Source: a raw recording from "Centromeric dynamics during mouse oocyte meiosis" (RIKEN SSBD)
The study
The dataset holds confocal time-lapses of mouse oocytes in meiosis, on SUMO, PIAS ligases, Sgo2 and PP2A at centromeres, and on centromeric cohesion.

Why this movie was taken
It is one of several recordings of oocytes expressing a construct known only from its folder name, UBC9, the SUMO-conjugating enzyme; others in the set express tagged SUMO2 or SUMO3. Nobody chose it for what it shows, so it may be uneventful. It is one of two recordings in its session, probably consecutive parts. Green is probably tagged UBC9; magenta is not named for this set and is probably H2B-mCherry (chromosomes). No treatment is recorded. Single panel, a maximum projection of 10 planes 2.7 µm apart, so depth is lost. 112 frames, about 6.62 min apart, from 0 to 734.4 min; the meiotic stage at time 0 is not recorded. 0.085 µm per pixel, field 30 µm. Images are smoothed, gamma 0.8, with one fixed contrast per channel, so a weak channel can show mostly background. Bleaching is uncorrected. Jumps of the whole field are probably the microscope re-centring.

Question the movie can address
Where is the green signal relative to the chromosomes, and how do both change over the recording?

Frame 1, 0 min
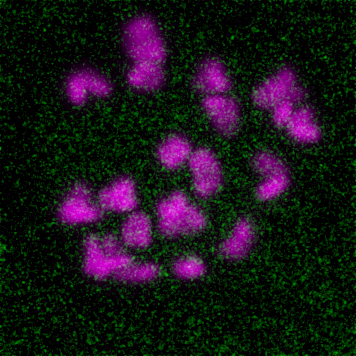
This is a mouse oocyte in meiosis I, with its chromosomes condensed into bivalents: paired homologues held by chiasmata and by cohesin along the arms. After nuclear envelope breakdown, microtubules normally gather the 20 bivalents, build a bipolar spindle without centrioles and align them over several hours. Separase then cleaves arm cohesin so the homologues part, while Sgo2-PP2A protects centromeric cohesin until meiosis II. UBC9, the only SUMO-conjugating enzyme, passes SUMO to its targets, often with the help of PIAS ligases. The recording can test whether the enzyme itself concentrates on chromosomes or centromeres as division proceeds.

The oocyte is almost certainly past nuclear envelope breakdown, in prometaphase I. Its chromosomes, presumably marked by H2B-mCherry, are compact, bent or two-lobed bodies scattered over about 22 µm, with no plate or spindle axis. Some overlap in projection, so not all 20 bivalents can be counted. The presumed UBC9 is faint and grainy throughout, with no centromeric foci, visible chromosome coating or nucleus-shaped pool. In a companion oocyte of this set the same signal fills the intact nucleus and disperses at breakdown, and its bivalents become this compact and separate only about 70-90 min later, so this oocyte was probably one to two hours past breakdown. The signal over the bivalents averages slightly above that around them, but so close to noise that fluorescence leaking from the chromosome label could explain it; weak binding is not excluded.

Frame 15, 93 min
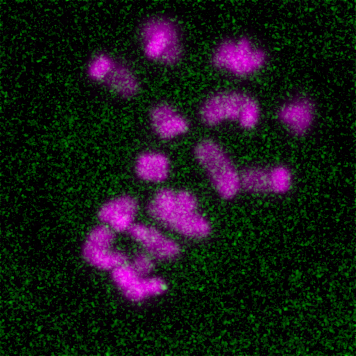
The bivalents are still being rearranged individually rather than gathered onto a spindle, so the oocyte has made little progress toward metaphase I in an hour and a half. Neighbours shift by a few micrometres: a two-lobed mass at one edge parts into two bodies by 20 min, so it was probably two overlapping bivalents. At the opposite side several bivalents crowd into a tangled group, while the rest stay well spaced and the whole set still spans about 24 µm.

Two curved bivalents lose their bend by about 33 min: one becomes a lasting rod, while the other first looks compact and then turns into a short rod. Microtubules pulling homologous kinetochores apart against the chiasmata could do this, but so could rotation into view. The bivalents share no clear common axis, which argues against an established bipolar spindle. Slow microtubule assembly is the likeliest explanation, since mouse oocytes normally take hours over this step; another oocyte with the same construct is also unaligned at this time.

The presumed UBC9 remains diffuse and near noise, with only the same slight average excess over the bivalents. One bright speck on a chromosome tip at 93 min is not enough to call centromeric recruitment.

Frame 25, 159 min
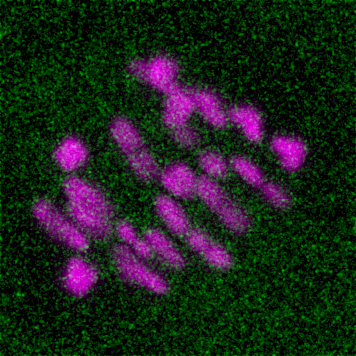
The oocyte has now oriented most of its bivalents along one axis, good indirect evidence that a bipolar spindle has formed and that it is well into prometaphase I. The turn is quick: bivalents still point in mixed directions at 112 min, but most lie parallel by 139 min and remain so at 159 min.

Many are now slender rods, some pinched into two lobes in the middle. Such shapes fit microtubules pulling homologous kinetochores toward opposite poles while chiasmata and arm cohesin resist. Shared orientation favours pulling over chance rotation, although kinetochore attachments are not visible. Congression lags behind: bivalents remain staggered over about 14 µm along the presumed spindle axis, without a tight plate. A few compact outer ones may be unstretched or seen end-on.

The presumed UBC9 still shows no visible chromosome or centromere enrichment; the speck at 93 min does not persist on that tip, so it was probably noise. From about 139 min, as the bivalents align, its haze becomes stronger on both poleward sides of the group than beyond the group's ends, the first sign of a pool in the spindle region. Binding to microtubules or simple access to a zone free of organelles could each produce it.

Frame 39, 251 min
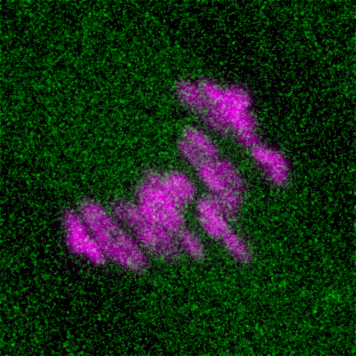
The oocyte is congressing its bivalents toward the spindle equator, moving into late prometaphase I without a tight metaphase plate yet. Bivalent centres staggered over about 14 µm along the presumed spindle axis now span roughly 8 µm, forming a broad, uneven band across it. The opposing pulls and pushes of a bipolar spindle on each bivalent would produce this. The last clear straggler, at one end of the band, stands apart at 192 min, rejoins by 218 min and appears as a rod parallel to its neighbours by 251 min, consistent with late bi-orientation, though rotation into view could contribute. No homologues separate, and the rods remain under apparent tension, as expected while arm cohesin is intact.

The presumed UBC9 still avoids any visible enrichment on chromosomes or centromeres. Its haze forms a corridor along the spindle axis: by 251 min the displayed signal on both poleward sides is about twice that beyond the band's two ends, and the two sides are nearly equal. This is probably the spindle region. Excluded organelles could leave more room there for soluble protein, or the enzyme could associate loosely with spindle components; a second oocyte with the same construct shows the same corridor.

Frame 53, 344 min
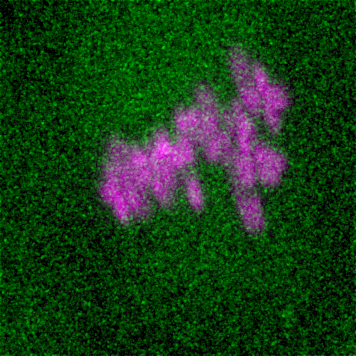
The oocyte holds its bivalents in a staggered band rather than a tight metaphase plate. The bivalents keep shifting individually, but their centres still spread over roughly 8-10 µm along the presumed spindle axis, while the band itself shortens slightly, from about 18 to 16 µm. Most remain parallel, and one on the trailing side is drawn into a slender rod by 311-331 min, consistent with continued poleward pulling against the chiasmata. No homologue sets move apart, so separase has probably not acted on arm cohesin. Unstable or still-correcting kinetochore attachments could maintain this stagger, although projection of a tilted plate would exaggerate it.

The rods turn together by about 25-30°, mostly after 304 min, suggesting that the whole spindle rotates, or that the oocyte does.

The presumed UBC9 haze strengthens on both poleward sides, more on one of them by 324-344 min, and both stay above the regions beyond the band's ends. The spindle-side pool therefore persists but becomes uneven; spindle tilt or uneven cytoplasm could explain the difference. One or two small specks recur beyond the weaker side, off the chromosomes, between 298 and 337 min. They could be a microtubule-organising centre or an aggregate, and nothing here decides. No centromeric foci persist, and the haze overlapping the bivalents does not establish binding.

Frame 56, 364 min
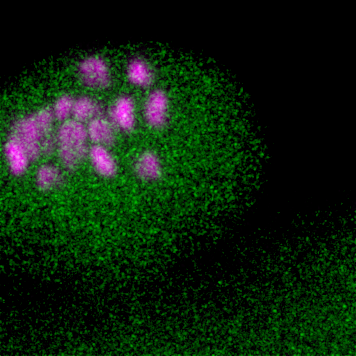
The oocyte has entered anaphase I and is now extruding its first polar body. Separase has presumably cleaved arm cohesin: the bivalents still joined at 344 min split into two well-separated sets by 351 min, about 10 µm apart, and at least 20 µm apart by 357 min. The near-synchronous split fits checkpoint release and APC/C activation, and it shows that this oocyte can enter anaphase from a band that is not a tight plate in projection.

By 364 min one set lies in a rounded cortical bulge, with a cleft beside it and a dim band beneath, probably the ingressing furrow. The sister set has left the field. Chromosomes in the bulge remain short, separate bodies, as expected of dyads held by protected centromeric cohesin.

The dark cell exterior shows that the haze is genuine cellular signal. It is somewhat stronger between the chromosomes and the furrow, perhaps around the central spindle, but the presumed UBC9 still does not enrich on chromosomes or centromeres.

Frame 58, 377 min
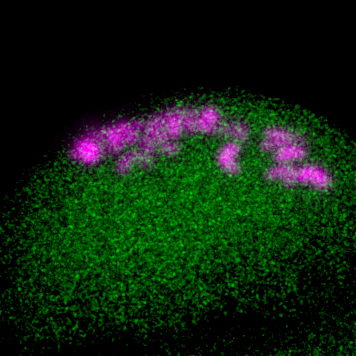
The oocyte is carrying its departing dyads right up against the cortex as polar body extrusion continues, fitting late anaphase or telophase I. At 364 min the set was scattered through the bulge; at 371 min it lies nearer the surface, and by 377 min most of it forms an arc about 22 µm long, with several chromosomes directly beneath the membrane. Spindle elongation, with a central spindle pushing from behind, could deliver them there. The bulge also broadens and flattens, so part of the change may be a disc of chromosomes turning edge-on. The dyads remain condensed, with no sign of nuclear reformation, as expected between the meiotic divisions.

The dim band beneath the bulge is clearest at 371 min and fits a furrow, but its completion cannot be judged.

The presumed UBC9 fills much of the bulge interior rather than a narrow midzone, weakening the central-spindle suggestion and favouring cytoplasm, and still shows no enrichment on chromosomes or centromeres.

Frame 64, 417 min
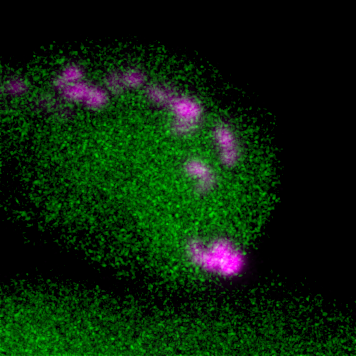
The oocyte is pinching off its first polar body, well into cytokinesis I. The bulge rounds up to about 20 µm deep, and from 397 min a dark cleft separates it from the cytoplasm below; by 417 min the cleft spans the field. An actomyosin ring closing around the central spindle would produce this, but a narrow bridge outside the imaged planes could remain. The faint patch in the cleft at 390-404 min is too indistinct to call a midbody.

The polar body's dyads are losing their common arrangement. Their nearly continuous arc at 384 min breaks into separate bodies, some lying a few micrometres inside the membrane, while several stay clustered beside the cleft. Spindle disassembly would release them this way, though cell rotation contributes to the changing view. They remain condensed, with no nucleus and no clear chromatid separation.

The presumed UBC9 fills the cytoplasm on both sides of the cleft, so the polar body inherits it, with no chromosome or centromere enrichment.

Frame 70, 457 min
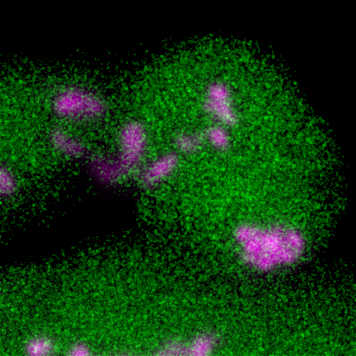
The polar body is changing shape after the cleft formed, while the dyads within it stay condensed. An indentation in its outer side at 430-443 min smooths out by 450 min, and by 457 min a different notch, nearer the middle of its outer surface, separates two lobes, with a faint chromosome body lying across the dark gap beside them. Cortical contractility could pinch it this way, but rolling or tilting of the cell would also change the outline. The dyads leave their arc beneath the membrane and scatter several micrometres inward, as expected once no spindle holds them, and the cluster beside the oocyte loosens and broadens after 443 min.

From about 430 min cytoplasmic signal increasingly joins oocyte and polar body beneath that cluster, so the cleft seen at 417 min did not establish complete separation. Overlap in projection, a remaining bridge or partial furrow regression are all possible.

By 457 min chromosomes enter view inside the oocyte, probably the retained sister set, spread too widely to suggest an aligned metaphase II plate. The presumed UBC9 remains cytoplasmic in both compartments, about equally strong in each, without chromosome or centromere enrichment.

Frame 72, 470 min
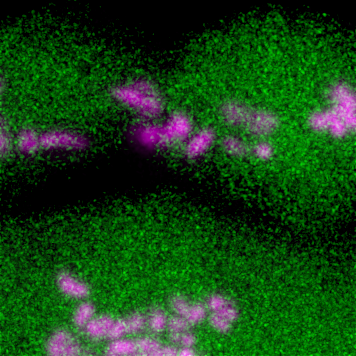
The polar body is probably rolling or churning against the oocyte. Relative to the oocyte chromosomes, its large dyad cluster moves about 6-7 µm away from the cleft, faster in the first step than in the second, while the dyads beneath the outer surface shift several micrometres toward the cleft. Opposite movement on the two sides suggests rotation or cytoplasmic flow rather than spindle transport. The lobe carrying the cluster also rounds up, and only a narrow dim neck joins it to its neighbour; a contracting cortex or a turning, folded cell could both give that outline.

A nearly continuous cleft reappears by 463 min, with only dim haze crossing it at one side by 470 min. This favours overlap in projection over furrow regression as the cause of the earlier joining, though a narrow bridge remains possible.

The oocyte's retained set is now better seen, though its deeper part is still out of view: short, condensed bodies, probably dyads, about 15 µm across and several rows deep. This fits assembly of the meiosis II spindle, without a tight plate.

One polar body chromosome lying in the dark gap carries almost no presumed UBC9 signal, so overlap elsewhere is probably surrounding cytoplasm, not binding.

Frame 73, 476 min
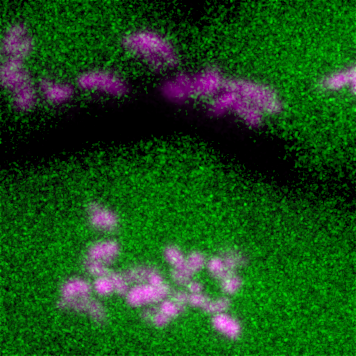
The oocyte's retained dyads are condensed but not yet organised on a clear meiosis II axis. Re-centring brings most of the set into view: short and two-lobed bodies in an open, irregular cluster about 15 by 11 µm, pointing in mixed directions. Spindle assembly may have begun, but a compact, bi-oriented array is not established; a tilted plate seen in projection could also look scattered.

In the polar body, the dyads' earlier movement does not simply continue. Several separate bodies now crowd into an overlapping mass along the cleft, by local flow or cell rotation. The cleft is darker and more continuous, and the haze that crossed it has largely cleared, which strengthens the case against furrow regression; a bridge outside the imaged planes remains possible.

The presumed UBC9 fills the gaps between the oocyte's dyads without outlining chromosomes or marking centromeres.

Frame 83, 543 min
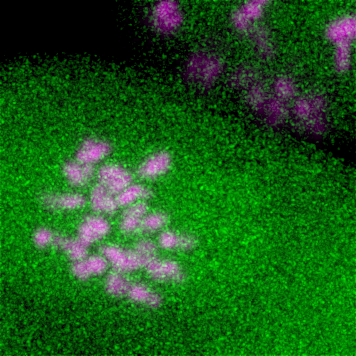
The oocyte is organising its retained dyads on a meiosis II spindle, in prometaphase II. At 490-496 min two dyads beside the cortex and one at the opposite flank stand apart, with the set up to about 20 µm across. All three then draw in, mostly after 496 min, and by 543 min they have joined a group roughly 14 µm across. Many dyads now point within about 30° of one axis, across the group, much as bivalents did in meiosis I; microtubules from opposite poles probably pull on sister kinetochores held by protected cohesin. The stagger persists, so this is not yet a metaphase II plate. About 19 bodies can be made out, close to the expected 20 dyads.

The polar body slides or rolls along the oocyte, exposing bare cortex, and its dyad mass loosens after 509 min. Haze crosses the cleft again, probably overlap.

The presumed UBC9 is stronger on both flanks the dyads point toward, more on one than the other, than beyond the other two sides of the group. This recalls the corridor seen in meiosis I, as expected if the pool re-forms with the second spindle. It still marks no chromosomes or centromeres.

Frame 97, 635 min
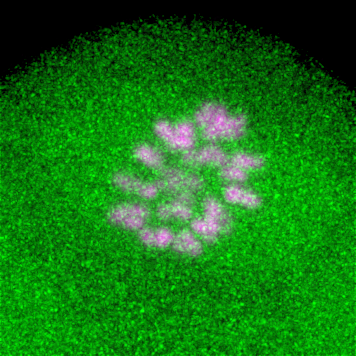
The oocyte keeps its dyads bi-oriented on the meiosis II spindle but has not settled into a tight metaphase II plate. The group, about 14 µm across at 543 min, narrows to an uneven band roughly 9-10 µm wide by 589-602 min, as if congressing, then opens again at 622-635 min into a rounded array about 13 µm across with fainter bodies in the middle. Many dyads still share a slanted axis. A tilting spindle, turning a ring-like plate partly toward the viewer, could explain this, as could dyads oscillating along the spindle. No sister sets separate, fitting intact centromeric cohesin.

The polar body slides or rolls about 13 µm along the cortex relative to these dyads by 589 min, and is gone from view by 622 min.

The presumed UBC9 is stronger on the two flanks the dyads point toward, again suggesting a spindle-side pool. Polar body chromosomes show little of it, so its overlap with oocyte dyads is probably surrounding cytoplasm; no centromeric foci appear.

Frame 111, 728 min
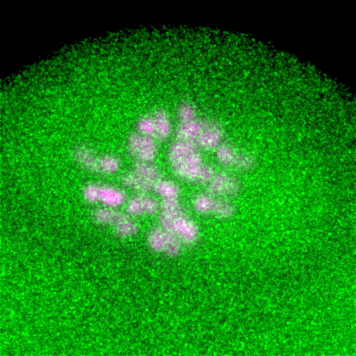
The oocyte remains in prometaphase II: its dyads are bi-oriented, apparently under tension, but still not gathered into a metaphase plate more than six hours after anaphase I. Mouse oocytes tracked elsewhere reach metaphase II about two and a half hours after anaphase I begins (PMC6680117), so this is late. Their group stays about 13-15 µm across, and most still point toward the same two flanks. Individual dyads keep shifting. One stands well apart on one flank at 668 min and is back beside the others by 681 min, while two or three on the opposite flank stay forward through most of the interval. The open, ring-like view at 635 min fills in by 648-668 min, weakening the tilted-plate explanation and favouring real stagger along the spindle. A partial gap at 728 min is not anaphase II, because two-lobed dyads persist on both sides, as expected with sister cohesion intact. Unstable attachments are possible. An oocyte of the same dataset expressing non-conjugatable SUMO3 forms a narrower band within five hours of its anaphase I, but one oocyte is too few to blame the construct rather than handling or imaging.

The presumed UBC9 stays stronger on both poleward flanks, supporting a spindle-side pool; whether it is soluble or loosely bound to the spindle cannot be told. It still marks no chromosomes or centromeres.

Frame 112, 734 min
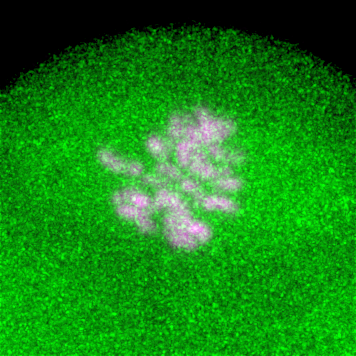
The oocyte draws its dyads closer together but ends the recording in prometaphase II, without a clear metaphase plate. The group shortens from about 14.5 to 13 µm along the presumed spindle axis. This is mainly because dyads on one flank shift inward by up to 2 µm, while the opposite flank and the cortex barely move. Ongoing congression could do this, but several bodies now overlap and lose their two-lobed outlines, so a turn or tilt of the spindle probably contributes. An earlier narrowing near 600 min reversed, so this single step does not show progress toward alignment. The partial gap at 728 min is largely broken up, confirming that it was not anaphase II.

The presumed UBC9 again fills the cytoplasm between dyads and is stronger on both poleward flanks, without centromeric foci or chromosome coating. Across the whole recording, the enzyme therefore shows no visible chromosome targeting, although weak or transient binding could be hidden in this haze.

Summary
In mouse oocyte meiosis, spindle tension aligns bivalents, separase releases arm cohesin so that homologues part, and protected centromeric cohesin holds the sisters as dyads for meiosis II. Here the oocyte, already past nuclear envelope breakdown, began with scattered, condensed bivalents and little order until about 112 min. By 139-159 min most bivalents lay parallel, indirect evidence for a bipolar spindle, and by 251 min they had congressed into a broad band. No tight plate was seen, yet the bivalents still joined at 344 min had split by 351 min, marking anaphase I. The oocyte extruded a polar body (364-417 min), whose dyads later scattered but showed no sign of rebuilding a nucleus. The oocyte's retained dyads gathered on a probable meiosis II spindle by 543 min, then stayed staggered in prometaphase II until 734 min, without anaphase II. Separase activity, cohesin and microtubules are inferred, not imaged. The presumed UBC9 remained cytoplasmic, stronger along the spindle axis, while its signal rose.

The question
The movie answers this partly. The presumed UBC9 fills the cytoplasm around the chromosomes, with no persistent centromeric foci or visible chromosome coating at any stage. Its signal is near noise at 0 min, moderate at 344 and 417 min, and strongest at 543-734 min. From about 139 min until anaphase I, and again in meiosis II, it is stronger on the poleward sides of the chromosomes than beyond the ends of their band. In the first hour and a half it averages slightly higher over bivalents than around them; leakage from the chromosome label could explain this, and it is no longer distinct by 251 min. Dyads look paler late on because cytoplasmic haze overlaps them in projection; a chromosome in the dark gap at 470 min carried almost none. The chromosome sequence is clear: scattered bivalents (0 min), aligned bivalents (344), separation (351-357), and dyads on the probable second spindle (543-734). Weak or transient binding is not excluded, especially early, and the tag's identity is assumed.

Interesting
1. The presumed UBC9 signal rises despite possible bleaching. A second UBC9 oocyte and one expressing non-conjugatable SUMO3 also brighten, so the rise is not special to UBC9; continued translation of injected mRNA could explain it. The polar body is about as bright as the oocyte until roughly 463 min and its visible part is dimmer by 543 min, but it is then leaving the field, so lower translation there is only a guess. A co-injected reference protein and a translation block would test it.

2. The spindle-side haze appears in both meiotic divisions, and in meiosis I of a second UBC9 oocyte. It may mark soluble protein in an organelle-poor spindle region, or loose binding. The SUMO3 oocyte shows no such poleward excess in meiosis II, which argues against a purely general effect, though it is a single oocyte. I am confident of the pattern and unsure of binding. Tubulin labelling, an inert fluorescent control and photobleaching would separate these.

3. Chromosomes never form a tight plate: anaphase I starts without one, and meiosis II dyads remain staggered more than six hours after it, although metaphase II elsewhere is reached in about two and a half (PMC6680117). A second UBC9 oocyte gathered its bivalents more tightly before its own anaphase at about 318 min, so the meiosis I stagger is not a fixed effect of the construct. Light damage, unstable attachments or tilt could contribute. I am confident of the stagger, not of a defect. Compare uninjected and catalytically dead UBC9 oocytes, with kinetochore and tubulin markers in three dimensions.

